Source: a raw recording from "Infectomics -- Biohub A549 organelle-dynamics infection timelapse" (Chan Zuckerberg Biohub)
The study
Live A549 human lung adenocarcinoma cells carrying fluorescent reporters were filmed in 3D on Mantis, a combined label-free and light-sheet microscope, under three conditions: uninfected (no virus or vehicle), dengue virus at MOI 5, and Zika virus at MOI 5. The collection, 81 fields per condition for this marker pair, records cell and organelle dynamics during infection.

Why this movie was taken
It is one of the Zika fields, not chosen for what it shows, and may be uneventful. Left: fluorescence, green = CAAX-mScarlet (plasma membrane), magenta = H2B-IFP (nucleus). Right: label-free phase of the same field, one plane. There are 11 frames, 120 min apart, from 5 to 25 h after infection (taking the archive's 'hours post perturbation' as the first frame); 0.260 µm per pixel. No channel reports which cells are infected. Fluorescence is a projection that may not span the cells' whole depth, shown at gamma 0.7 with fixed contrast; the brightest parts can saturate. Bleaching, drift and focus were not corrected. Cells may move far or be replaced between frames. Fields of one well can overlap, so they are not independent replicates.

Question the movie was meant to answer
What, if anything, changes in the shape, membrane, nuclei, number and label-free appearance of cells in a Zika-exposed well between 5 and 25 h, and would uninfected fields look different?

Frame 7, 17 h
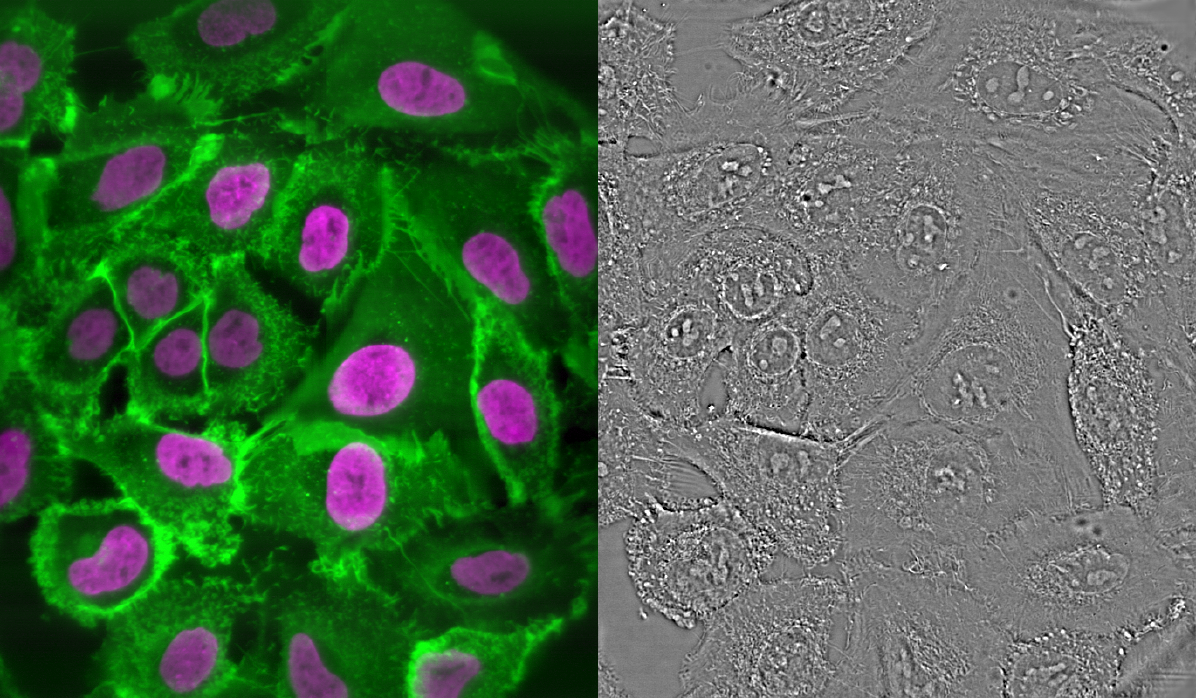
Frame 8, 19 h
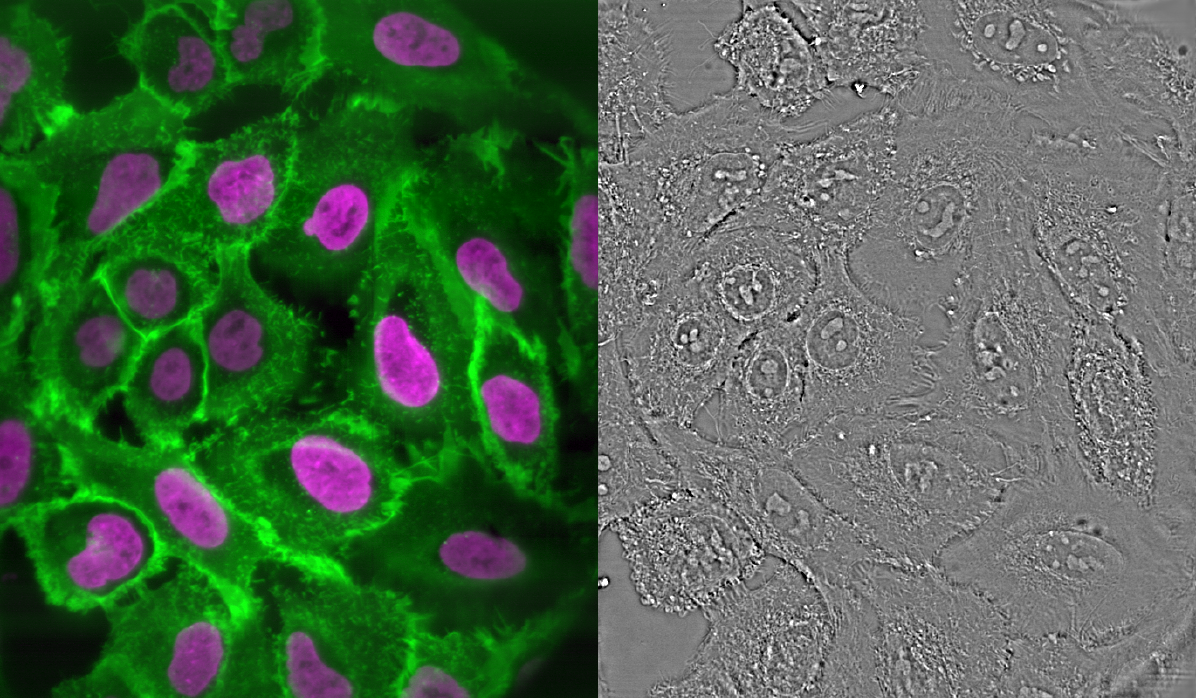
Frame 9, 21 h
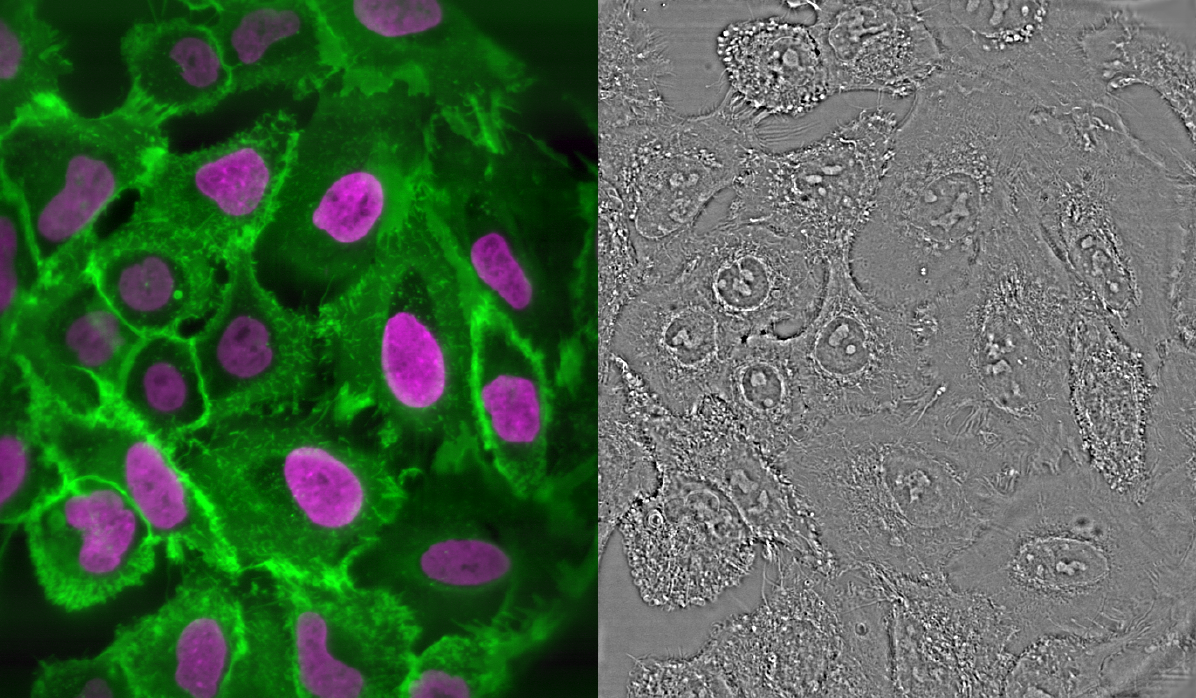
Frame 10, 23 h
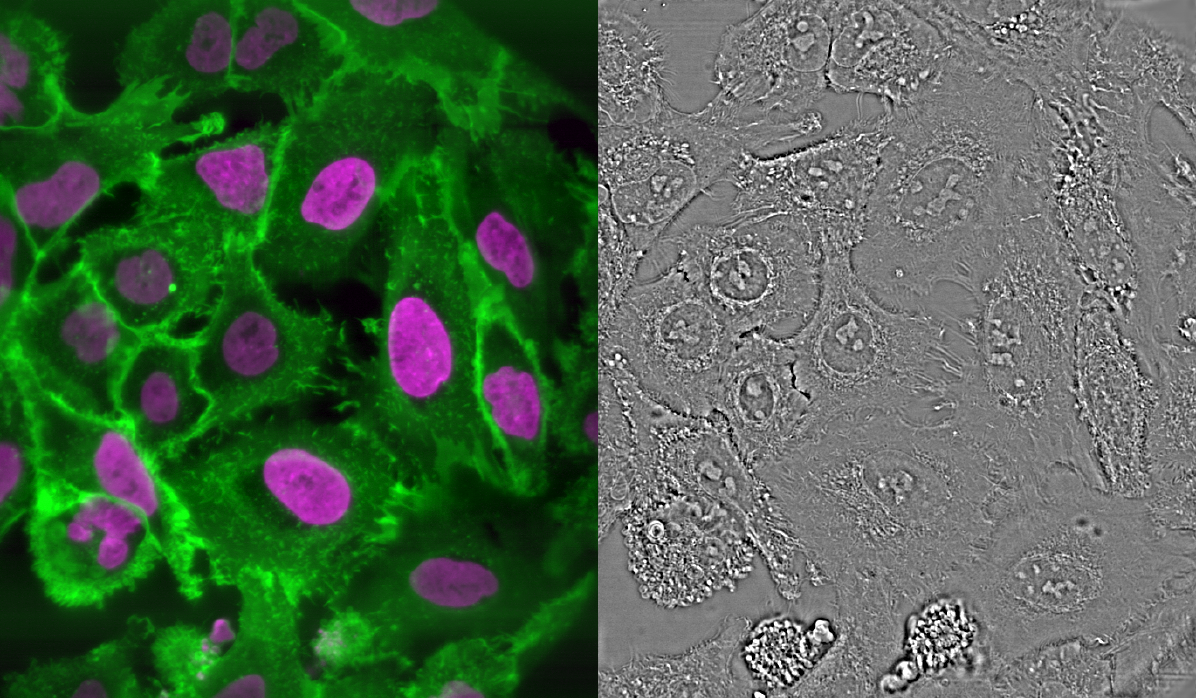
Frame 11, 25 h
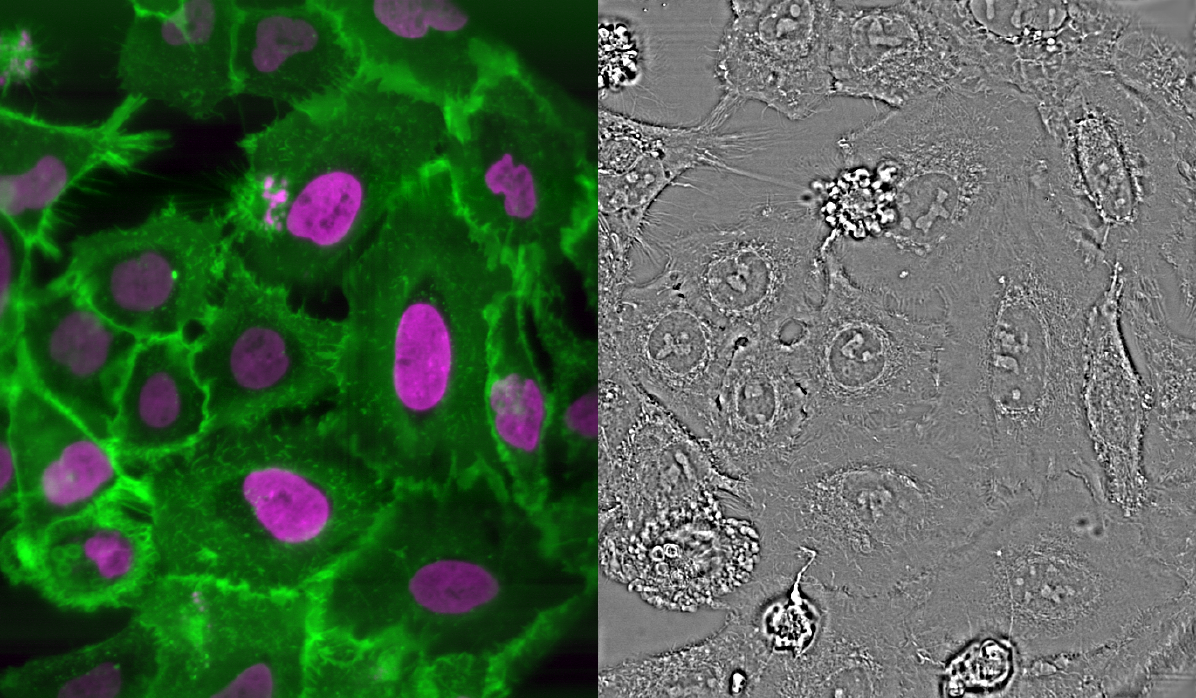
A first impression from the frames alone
Two different late declines in one field: slow vacuolation with attachment versus abrupt blebbing with H2B fragmentation. The lower-left cell stays attached for hours while its nucleus deforms, vacuoles accumulate and its H2B patch shrinks without brightening. The cell above the foursome goes from spread to a blebbed body with bright H2B fragments within one two-hour interval. The first resembles the vacuolating, paraptosis-like decline described for Zika in other cells; the second resembles apoptosis. A guess is that the vacuolating cell carries virus and at least some apoptotic cells are bystanders or are responding earlier in their own infection. They could also be different stages or speeds of one process.

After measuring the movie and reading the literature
Slow and abrupt decline in one Zika field
In one Zika-exposed field, one cell slowly rounded up and deformed its nucleus without being seen to die while four others ended as blebbed, broken-up bodies (three seen intact one frame earlier), and the movies cannot tell whether these are two kinds of death or one.

What cannot be tested comes first. No channel reports infection, caspase activity or membrane permeability, and sampling is every 2 h. Mode of death, cause and the idea that abrupt deaths are bystanders are therefore untested.

What is seen: four cells in the main field end as blebbed bodies with H2B fragments. Three were followed from an intact state one frame earlier: the cell above the foursome and two lower cells. The fourth lies at the upper left at 25 h. One cell, lower left, stays attached from 13 to 25 h while its nucleus passes from crescent to kidney to multilobed and then compact. It is not seen to die.

Two details of the first description are weak. 'Vacuoles accumulate' rests on one ring at 21-23 h and three at 25 h, CAAX-positive; the rest is granules and blebs. The H2B patch falls from 294 to 117 µm2 and by 67% in integrated signal between 21 and 25 h, more than the field's 33%. But the same nucleus had doubled in integrated signal between 15 and 17 h with the field unchanged. The projection probably misses part of this cell, so it could have produced some or all of the shrinkage. Projection does not explain the H2B fragments or phase blebs, which agree in both panels.

One process or two? In Zika field 8008 one vacuolated cell at 19 h is rounded with small H2B remnants at 23 h: one event, identity by position. In 3004 one cell rounds and notches its nucleus at 23-25 h. Against a shared process, 0 of 3 followed abrupt deaths had a visible prelude, the slow cell has no endpoint, and its rings do not resemble the 8008 vacuoles. In dengue, two cells became vacuolated between 23 and 25 h with intact nuclei, so vacuolation is not unique to the Zika well. Two uninfected fields gave no clear new corpse by eye, though the roughness score flagged objects there too, and one held a tall granular cell that survived. One well per condition prevents any claim about virus effect.

I lean weakly to one variable decline (40%), against separate programmes, juxtanuclear remodelling and an unrelated sick cell (20% each). The record has no paper. The nearest opened paper describes vacuolation and apoptosis together in Zika-infected neural progenitors, and blebbing is known in Zika-infected A549. What is left as new is one slow A549 cell, filmed without its end.

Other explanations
(1) Two separate programmes, paraptosis-like and apoptosis (about 20%). For: different tempo and H2B outcome; 0 of 3 followed abrupt deaths with a prelude. Against: only 1-3 vacuoles in the slow cell, CAAX-positive, unlike the ER-derived vacuoles reported for Zika, though CAAX can mark some internal membranes (general knowledge); no endpoint seen; 1 vacuolated cell in 8008 collapses.
(2) Remodelling: a juxtanuclear replication or aggresome-like cluster indents the nucleus (about 20%). For: CAAX puncta in the nuclear concavity at 17-19 h; such clusters are reported in Zika-infected A549 and delay death. Against: the concavity is already there at 13 h; no viral marker; lobulation and compaction at 23-25 h go beyond indentation.
(3) An unrelated sick, multilobed or debris-engulfing cell, with projection height effects (about 20%). For: H2B signal doubles in 2 h; uninfected 4005 holds a tall granular attached cell that flattens and survives; rings could be engulfed bodies. Against: no such nuclear collapse in 2 uninfected fields, too few to exclude it.
(4) Slow cell infected, abrupt ones bystanders: untested, neither supported nor excluded.

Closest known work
Nearest opened: PMC9555206 (by passages). Zika-infected neural progenitors show vacuoles called paraptosis-like (217 of 247 infected cells vacuole-positive) together with apoptosis and necrosis. Same: both forms in one system. Differs: cell type, EM, up to 72 h, virus marked. Left as new: only that a slow and an abrupt form are filmed in one A549 field, with 1 slow cell and no infection marker.
PMC7349056 (opened by passages): Zika in A549; shrinkage, blebbing and caspase-3/7 activity, strongest in RIG-I knockouts at 4 days, MOI 0.1. Same cell line, virus and blebbing form; later, no slow form.
PMC13288479 (opened by passages): Zika in A549, asymmetric clusters in an aggresome-like cage beside the nucleus, delaying death. Related to the concavity only.
Monel et al. 2017, EMBO J, PMC5470047 (not opened; cited within): massive vacuolation and paraptosis-like death in HeLa, fibroblasts and astrocytes.
PMC7697661 (not opened, abstract): neural progenitors, vacuoles and TRAIL-mediated apoptosis.
PMC9267113 (not opened, abstract): non-viral vacuolation (methuosis) in A549.

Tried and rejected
Phase-roughness detection of corpses at two thresholds: recovers all four main-field corpses but is not specific, since spread edges, mitoses and granular cells score, including in uninfected fields; deaths were judged by eye, unblinded. A check output was cut before the second uninfected and dengue movies; a check completed it. Watershed separation of the lower-left nucleus at 23 h failed (merged with its neighbour), as did the frame-11 measurement of the fragmented cell; both discarded. The automatic ring finder fitted only one of three rings at 25 h. Movies 3003, 1002 and uninfected 3001 were not opened (limit of five). No further test was run at revision: the call budget was spent. The first version gave the one-process reading 60%; lowered because it rests on one event.

